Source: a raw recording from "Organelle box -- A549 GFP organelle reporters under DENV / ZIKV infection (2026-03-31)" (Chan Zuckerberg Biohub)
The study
Live A549 human lung adenocarcinoma cells, each well carrying one GFP-tagged organelle marker, were imaged in 3D every 6 h on a spinning-disk confocal in uninfected, Dengue-infected and Zika-infected wells.

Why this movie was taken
It is one of nine fields from the Zika well (D6) with this marker, part of a systematic collection for comparing organelles across conditions; it was not chosen for what it shows. Companion fields come from uninfected wells (A6, B6) and a Dengue well (C6). Left panel: GFP-tagged RAB11A, a marker for recycling endosomes, as a maximum projection that may not span the cells' whole depth, at reduced size, gamma 0.7, fixed contrast; the brightest parts can saturate. Right panel: label-free phase of the same field, one plane. Scale 0.352 µm per pixel. Only four frames, at 0, 6, 12 and 18 h after the first; filming began a few hours after virus was added, exact delay and dose not given. No channel reports which cells are infected. Cells can move, divide or detach unseen between frames. Bleaching, drift and focus are uncorrected. Fields of one well may overlap and are not independent replicates.

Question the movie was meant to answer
In a Zika-exposed well, do RAB11A distribution and brightness, or cell shape and number, change over 18 h, and does any change differ from uninfected fields?

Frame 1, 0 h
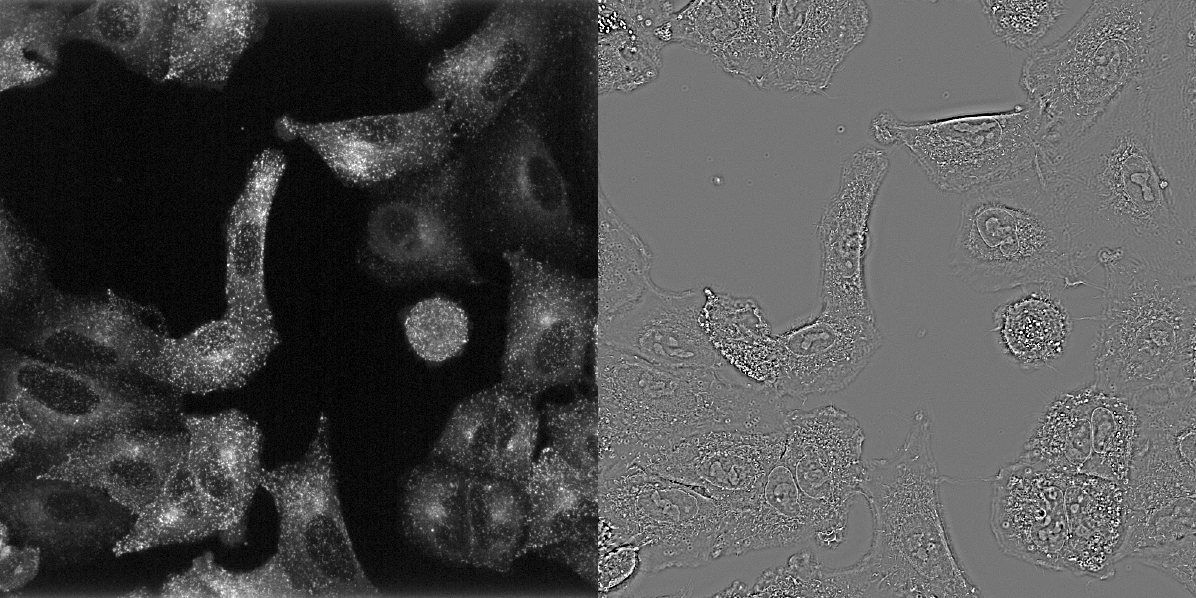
These A549 epithelial cells use RAB11A, a small GTPase, to send internalised membrane and receptors back to the surface. In its active form it recruits effectors that couple recycling vesicles to motors. Many cells gather these carriers around the centrosome beside the nucleus, while others patrol the periphery. Zika enters by endocytosis and replicates on ER membranes, so any effect on RAB11A could come from altered trafficking, virus egress or general stress; the time course asks whether one appears.

At this early stage the recycling system looks organised. RAB11A marks separate puncta throughout the cytoplasm, largely spares the nuclei, and in several cells concentrates into a juxtanuclear cluster. The paired cells at the lower right each hold such a cluster on the side away from their shared border, perhaps as recent sisters. Marker level differs widely between neighbours, probably reflecting expression and cell thickness, so brightness cannot identify infection.

Most cells are flat and adherent in loose islands with open substrate between them. One isolated cell is spherical, with puncta spread across it and no visible nuclear gap or cluster; it may be in mitosis or losing adhesion. A compact, granular cell beside the elongated one may also be retracting. Neither can be attributed to Zika.

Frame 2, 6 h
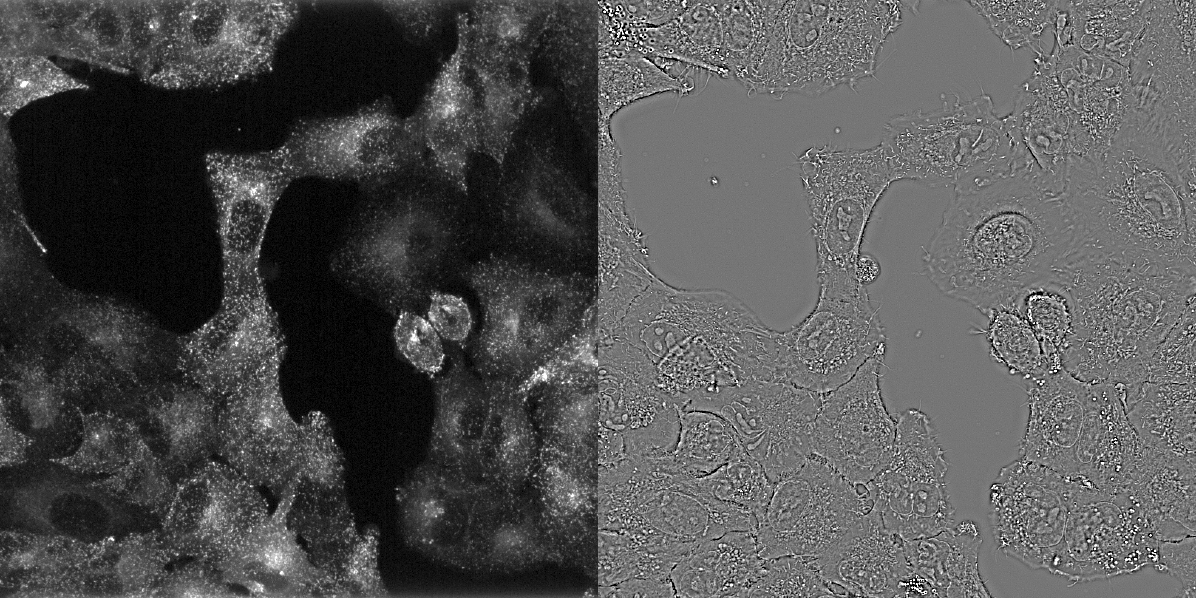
The population is still growing and spreading, raising cover from about 59% to 71% of the field, with no obvious collapse of the recycling system. Two small, rounded cells now lie side by side near where the isolated sphere was, probably its daughters, which would favour mitosis over the loss of adhesion I considered earlier. Six hours is long for a normal division, though, so mitosis may have been delayed, or another cell may have divided. RAB11A has gathered into bright patches inside each and along their margins, with darker, probably nuclear, areas. In other cells, RAB11 and its effector FIP3 travel into the furrow and midbody, where they are needed for abscission [PMC3310825]; this pair may be at that late stage.

Elsewhere, cells extend over open substrate and join neighbours. The elongated cell keeps its length but fans out its free end from roughly 13 to over 30 µm and meets the cell above, bridging the islands. Its RAB11A cluster sits between the nucleus and this new edge, well placed to supply it with membrane, though supply itself is not seen. Puncta and juxtanuclear clusters persist; hazier RAB11A in some cells may reflect flattening or focus. Nothing here distinguishes Zika from normal growth.

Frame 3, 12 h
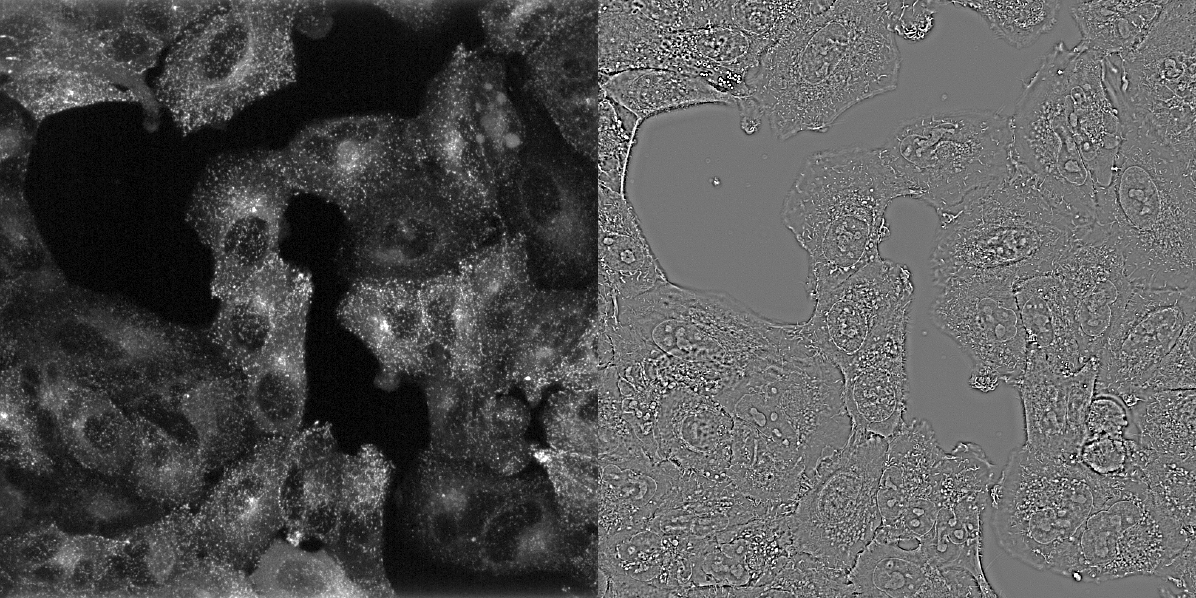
The small rounded pair has probably completed division and returned to interphase. Two flat, adherent cells now lie side by side where it sat, supporting mitosis over detachment. Each has a RAB11A cluster beside its nucleus, on the side away from the sister, and puncta line their shared border. That suggests recycling carriers have reorganised around the centrosome while also supplying the new contact, although trafficking itself is not visible.

The large, weakly labelled neighbour has spread to meet them. The formerly elongated cell is now short and broad, and two similar cells, each with a nucleus and a RAB11A cluster, are stacked below it where one stood at 6 h; that cell has probably divided unseen, or a neighbour has moved in. Another tight, rounded pair appears lower right, possibly a new division or dying cells.

One upper-right cell now contains several smooth, filled RAB11A-GFP bodies, the largest 5 to 6 µm across, far larger than endosomal puncta. They lie around the granular zone beside a lobed nucleus, and the largest matches a rounded, granule-free outline in phase, so it seems to be a discrete compartment. They could be swollen compartments, marker aggregates or stress-related structures; infection is possible but untested. Most neighbours retain ordinary puncta and clusters, so there is no population-wide RAB11A disruption.

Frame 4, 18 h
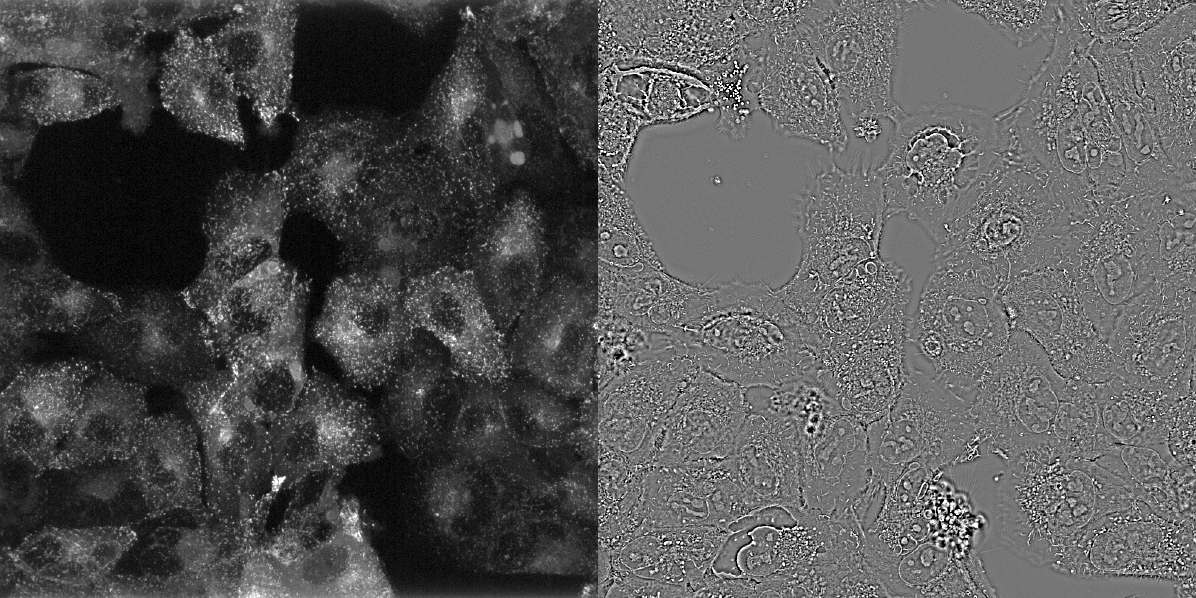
The monolayer is still closing its gaps, but several cells now look stressed. Cells on either side of the central cleft have advanced and meet lower down. The two probable sisters have largely lost their puncta-lined border as their nuclei moved apart; each still has more RAB11A on one side of its nucleus, so whether the clusters themselves have loosened is unclear. Where the rounded pair sat, dim flat cells share a puncta-lined border, favouring division over the death I left open. The large upper-left cell has probably divided too.

Against this growth, the filled RAB11A bodies persist in the upper-right cell, arguing against brief endosomal swelling, and similar smooth bodies now lie in other cells: beside nuclei in the bridging column, where bright-rimmed vesicles match them in phase, and next to a beaded, blebbed mass in the lower centre that resembles a dying cell. Vacuole-like structures partly ring the upper-centre cell's nucleus. Upper-left and lower-left cells hold large clear chambers poor in RAB11A; one squeezes its RAB11A between two chambers, the other has its nucleus indented by one. In other cells Zika dilates the ER into such vacuoles before a paraptosis-like death [PMC6971992], but ordinary stress would also fit. Most cells keep normal puncta, so RAB11A is not redistributed field-wide; linking the exceptions to Zika needs infection labelling.

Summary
RAB11A marks the carriers that return internalised membrane and receptors to the A549 cell surface, from peripheral puncta and from a cluster usually gathered near the centrosome. At 0 h the cells form loose islands with both pools, and one cell is spherical. By 6 h a small rounded pair lies near the sphere's position, and at 12 h two flat cells lie there, with clusters beside their nuclei and puncta along their border. This sequence fits division and re-spreading, though parentage across 6 h gaps is inferred. By 18 h the probable sisters have moved apart and that border has largely gone.

Meanwhile the elongated cell fans out and bridges islands by 6 h, shortens and broadens by 12 h, and cells on both sides of the cleft advance until they meet by 18 h, leaving some gaps open. A growing minority departs from this pattern: filled RAB11A bodies appear in one cell at 12 h and in several by 18 h, when a few cells also hold vacuole-like structures or clear chambers and a blebbed mass suggests death.

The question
This movie answers it partly. Cell cover rises from about 59% to 71, 79 and 82% of the field, apparently through spreading and probable division; cells were not counted. Mean RAB11A signal over cells stays within about 8% and its graininess is constant, so there is no field-wide change in brightness or redistribution, although thickness, focus and bleaching affect both. Individual cells do change: the filled bodies (12 and 18 h) and the vacuole-like structures, clear chambers and blebbed mass (18 h).

Companion fields help with the comparison. In two uninfected fields cover also rises (60 to 98% and 45 to 77%) and brightness falls only 6 to 8%, so neither separates the conditions. But two other fields of the Zika well show the same filled bodies, vacuole-like chambers and beaded remains by 18 h, and I saw no comparable group of changes in the two uninfected fields. One Dengue field had a foamy, vacuolated cell. This suggests a Zika-well effect in a minority of cells. It was judged by eye, from one Zika well whose fields may overlap, and infected cells are not identified.

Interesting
1. The filled RAB11A bodies in one upper-right cell, the largest about 5 µm across, are still present 6 h later, and similar bodies appear in other cells by 18 h. They could be swollen recycling compartments, marker aggregates or pockets of cytosol enclosed by remodelled membrane. In A549 cells Zika gathers its replication membranes into an aggresome-like mass at the microtubule-organising centre [PMC13288479], close to where RAB11A clusters. I am confident they persist and spread to more cells, but not of their identity. Co-staining for LAMP1, endogenous RAB11A, dsRNA and vimentin, with correlative electron microscopy, would separate these.

2. By 18 h vacuole-like structures partly ring the upper-centre cell's nucleus, and an upper-left cell has its RAB11A confined between two clear chambers. Expanding ER, as in Zika-induced paraptosis-like death [PMC6971992], may be displacing the recycling compartment. Confidence is moderate that RAB11A is poor in the chambers, low for the cause. ER and centrosome markers, NS3 or dsRNA staining, and imaging every few minutes would show the order of events.

3. Probable sisters have puncta along their shared border at 12 h and largely lose them as they separate by 18 h. RAB11A may supply young contacts temporarily. Confidence is moderate for the pattern, low for the function. Track sisters and unrelated neighbours with E-cadherin, with and without RAB11A knockdown, in uninfected wells too.

